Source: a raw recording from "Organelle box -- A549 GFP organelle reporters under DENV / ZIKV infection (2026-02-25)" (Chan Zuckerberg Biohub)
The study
Live A549 human lung adenocarcinoma cells, each well carrying one GFP-tagged organelle marker (EDC4, MAP1LC3B, NCLN, ATP1B3 or GOLGA2), were imaged in 3D every 6 h on a spinning-disk confocal under four conditions: two uninfected replicate wells, Dengue virus and Zika virus.

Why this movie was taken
It is one of 17 uninfected control fields (wells A3 and B3; this one is B3) filmed with the NCLN marker, for comparison with 9 Dengue and 8 Zika fields. Left panel: GFP-tagged NCLN, an endoplasmic reticulum marker, as a maximum projection that may not span the cells' whole depth, reduced in size, gamma 0.7; the brightest parts can saturate. Right panel: label-free phase of the same field, one plane, reconstructed from brightfield. Scale 0.352 µm per pixel. Only 4 frames, at 0, 6, 12 and 18 h after the first, so cells can move, divide or detach unseen between frames. Contrast is fixed across movies with this marker; no correction for bleaching, drift or focus was added. No virus was added to this well. Virtual-stain channels are not shown. The field was not chosen for what it shows and may be uneventful.

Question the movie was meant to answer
Without virus, what do the distribution and brightness of the NCLN reporter, and the number, shape and arrangement of the cells, look like over 18 h, and does anything change?

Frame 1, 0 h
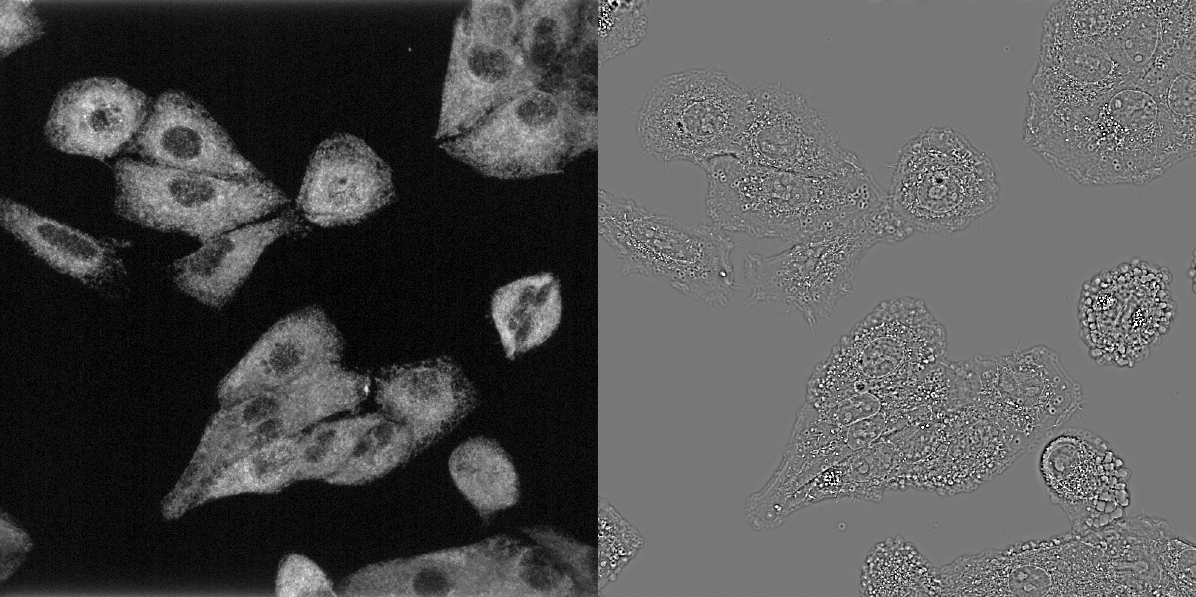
These are A549 lung adenocarcinoma cells, an epithelial line that spreads flat and grows in islands. Nicalin (NCLN) is an ER membrane protein that, in other work, joins a translocon-associated complex engaged in making multi-pass proteins [PMC7505659], so its GFP tag shows where ER membrane lies. Dengue and Zika viruses translate their polyprotein at this membrane and fold it into replication compartments. This virus-free well asks how much the ER and the cells change by themselves over 18 h.

At the start, most cells look healthy and well spread, and they sit in loose islands with ample free space to move and divide. Their ER fills the cytoplasm as a fine mesh, densest around the nucleus and thinning toward the lamella, while most nuclei exclude the reporter. NCLN brightness varies roughly twofold between spread cells, and no large ER aggregates are evident.

A few cells are compact and rounded, two of them conspicuously blebbed in phase. The more isolated one is probably a doublet or a binucleate cell: a thin straight line crosses its middle in phase, and two elongated NCLN-poor strips, likely nuclei, lie side by side along it. Its ER hardly enters the blebs, so its fluorescent outline is smaller than its phase outline. A recent division, slow spreading or stress would all fit; one time point cannot decide. Such cells therefore occur without infection.

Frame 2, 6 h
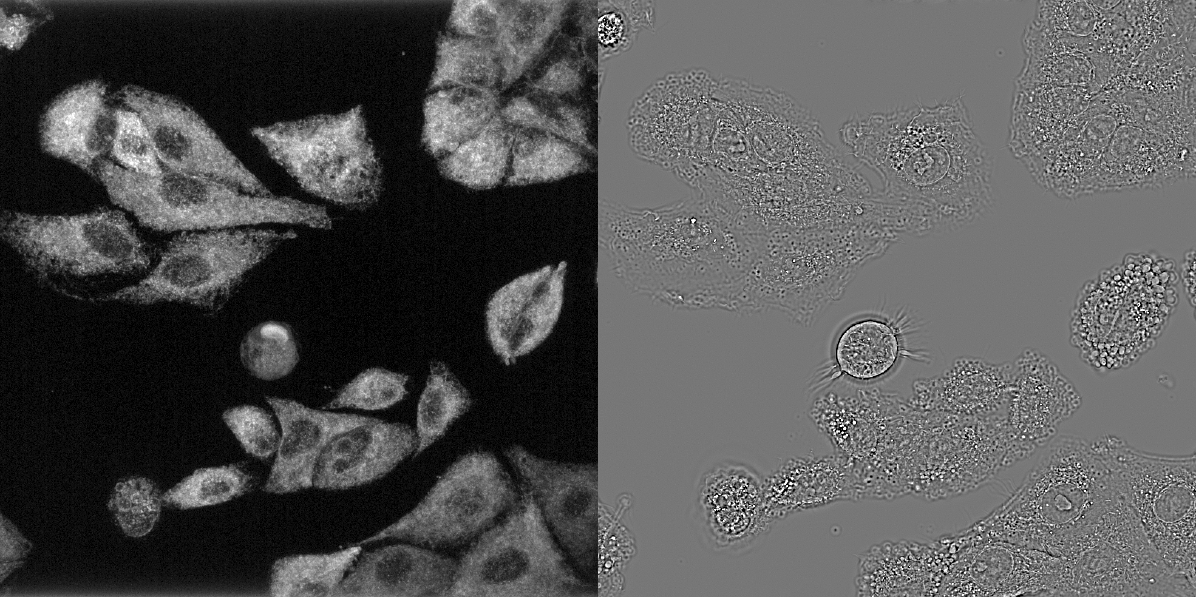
The cells stay motile and well attached, and the islands reorganise while the ER keeps its perinuclear-to-lamella mesh. The left-edge cell has spread beside the upper island, and the rounded cell near that island is now flatter and angular. A small NCLN-bright cell has appeared among the upper island's four, probably by division. The lower island's cell bodies are smaller and separated by NCLN-poor seams, but phase shows cytoplasm still bridging them, so ER has drawn back from the margins rather than the cells parting. A vacuolated ball, with NCLN around many small dark holes, now sits at this island's tip and may be a dying cell.

The lower island's uppermost cell has probably rounded up: a smooth sphere about 20 µm wide, held by retraction fibres, stands about 9 µm from where its nucleus lay. This suggests mitotic rounding. Its NCLN is mostly even, with a cap nearly three times brighter on one side. No chromosomes are visible, so early detachment or death remains possible.

Of the two blebbed cells, the one near the bottom island has gone from its site, and a spread, nucleated cell now lies on that island's nearest edge; it has probably flattened and joined. The isolated blebbed doublet stays blebbed but has lengthened and covers about a fifth more area, its midline still visible. Six hours without disintegration argues against rapid death.

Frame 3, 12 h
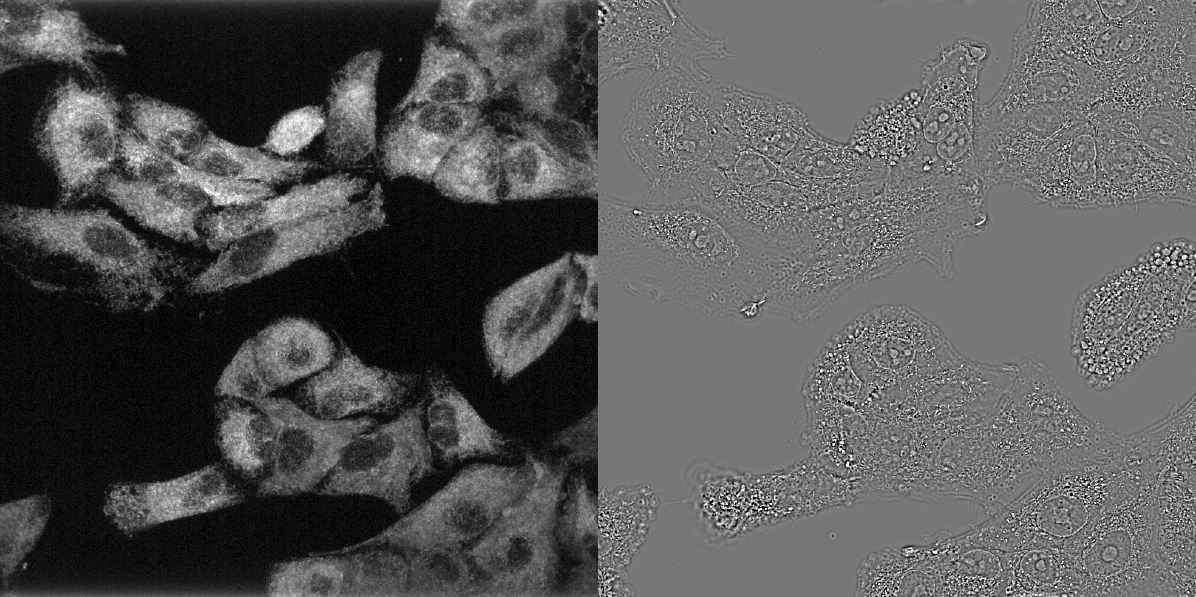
The cells multiply and spread, and the islands are starting to join. The smooth sphere has gone without leaving debris, and two adjoining, nucleated cells with ordinary reticular ER now lie within about 20 µm of its site, capping the lower island. They are probably its daughters, which favours mitosis over death, although cytokinesis fell between frames and a neighbour could have moved in. The bright NCLN cap has gone too, so that ER arrangement was probably temporary. The upper island has gone from about five nuclei to seven with no obvious source of incoming cells, so division there is also likely.

Where the single-nucleus angular cell stood there are now an elongated cell with two closely apposed nuclei in phase and a compact, granular, NCLN-bright body without a visible nucleus. The two nuclei suggest nuclear division without completed separation, or two overlapping cells; the origin of the compact body is unclear, and its brightness may reflect thicker ER in projection. Upper-island cells have stretched toward the right-hand island, nearly closing the gap, and the lower island has met the bottom one.

The isolated blebbed doublet persists, larger and still attached. Two NCLN-poor nuclei now lie clearly on either side of its midline, so it is probably two closely joined cells, and its blebbing is lasting rather than ordinary mitosis or rapid death. Elsewhere, ER pattern remains broadly stable.

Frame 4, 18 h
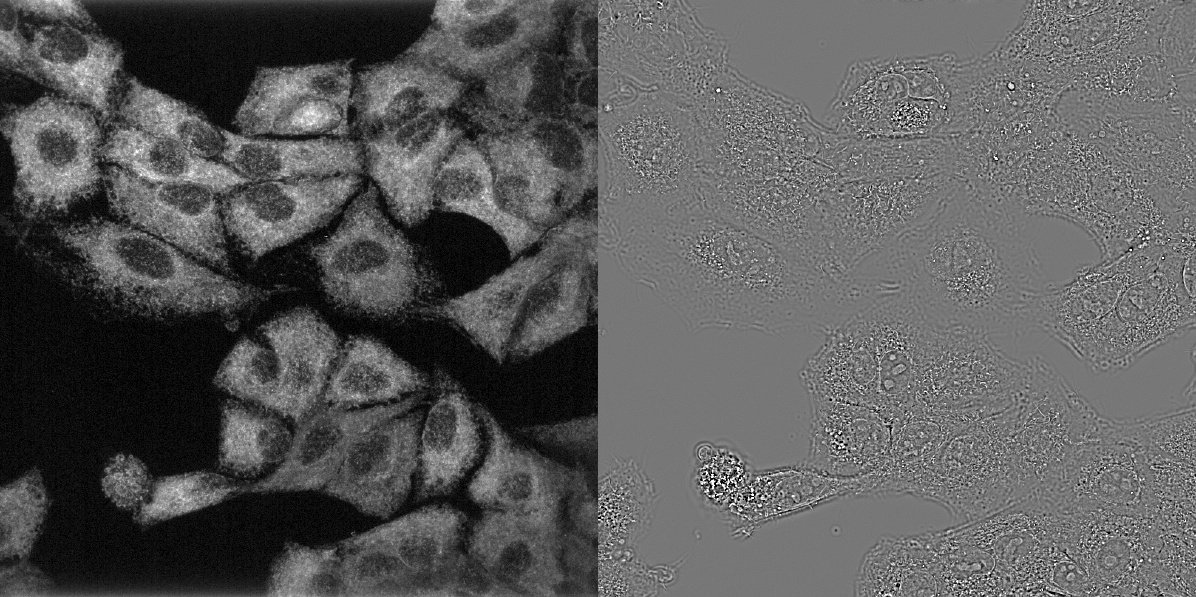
The islands are joining into a more continuous sheet as cells spread and form new contacts, and cells now cover almost four fifths of the field in phase, against about 70% at 12 h. A broad cell occupies the gap below the upper and right-hand islands, its ER thinning into the lamella. It is probably the upper island's lowest elongated cell, which would have moved about 38 µm, since that island's seven nuclei are otherwise accounted for.

The blebbed doublet has flattened, lost nearly all its blebs and reached the right-hand island, leaving a cell-free pocket. A junction line now separates two cells, each with its own nucleus, so they have recovered and spread, and the long blebbing was not a path to death.

The compact NCLN-bright body beside the upper island now lies within its neighbour's outline, ringed by a smooth, closed, NCLN-poor rim and still granular in phase. A rim like this fits an engulfed cell in a vacuole (cell-in-cell), but one cell overlying the other could look similar in a projection.

At the lower island's tip, the vacuolated ball again stands apart from the tapered cell it adjoins, without a clear nucleus, and may be dying.

Elsewhere the ER keeps its perinuclear mesh, with NCLN on average only slightly dimmer as cells flatten, so this uninfected well changes in cell shape and arrangement far more than in ER pattern.

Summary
A549 cells keep NCLN in ER membrane, where other work places it in a translocon for multi-pass proteins [PMC7505659]. The ER is a mesh, dense around the nucleus and thin in the lamella, and it is remodelled as cells spread, round up and move. At 0 h the cells form loose islands. By 6 h one blebbed cell has probably flattened into the bottom island, and a smooth sphere on retraction fibres, probably mitotic, stands where the lower island's uppermost cell lay; at 12 h two nucleated cells with ordinary ER lie near its site. From 12 to 18 h cells stretch across the gaps, the islands join into a more continuous sheet, and an isolated blebbed doublet flattens into two ordinary-looking cells touching the right-hand island. A vacuolated ball at the lower island's tip, present from 6 h, is the one likely dying cell.

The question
Without virus, NCLN keeps a perinuclear-to-lamella mesh and is excluded from nuclei, except where thick cells hide them in projection, with no lasting large aggregates. Median NCLN brightness within cells falls by about 14% over 18 h, and by 6–11% in three other uninfected fields, one of them overlapping this one; thinner, flatter cells could explain it, though bleaching is not excluded. Cell arrangement changes much more: NCLN-positive area rises from 35% to 61% of the field and phase-visible cell area from about 53% to 79%. The upper island goes from four nuclei to seven by 12 h with no obvious incoming cells, so division is likely, but none was caught. The movie answers the question partly: clearly for ER pattern and arrangement, weakly for single-cell fates, given 6 h gaps and one field.

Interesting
1. Long-lasting, reversible blebbing. The isolated doublet blebs at 0, 6 and 12 h and is flat at 18 h as two nucleated cells; a second blebbed cell probably flattened within 6 h. Delayed spreading after plating or after a division could explain this. Recovery is well supported; the cause is unknown. Test: image every 5–10 min with DNA, caspase and myosin reporters.

2. Possible cell-in-cell. A compact NCLN-bright body beside the upper island at 12 h lies within a neighbour's outline at 18 h, inside a closed NCLN-poor rim. In other work, adherent epithelial cells can engulf a rounded, dividing neighbour [PMC5505699]; simple overlap is also possible, and confidence is low to moderate. The neighbour appears to have two nuclei. Test: inspect the original z-stacks, then use membrane and lysosome markers.

3. NCLN cap in the rounded sphere. At 6 h a cap covering about a tenth of the sphere is nearly three times brighter than the rest, and no cap remains at 12 h. In other dividing cells the ER gathers around both spindle poles [PMC6713755], and a rounded, probably mitotic cell in another uninfected well shows an NCLN-poor centre and no cap, so one-sidedness is not the rule. An uneven ER share, tilt or projection could each produce it; confidence is low. Test: image chromosomes and a second ER marker through division and measure NCLN in both daughters.

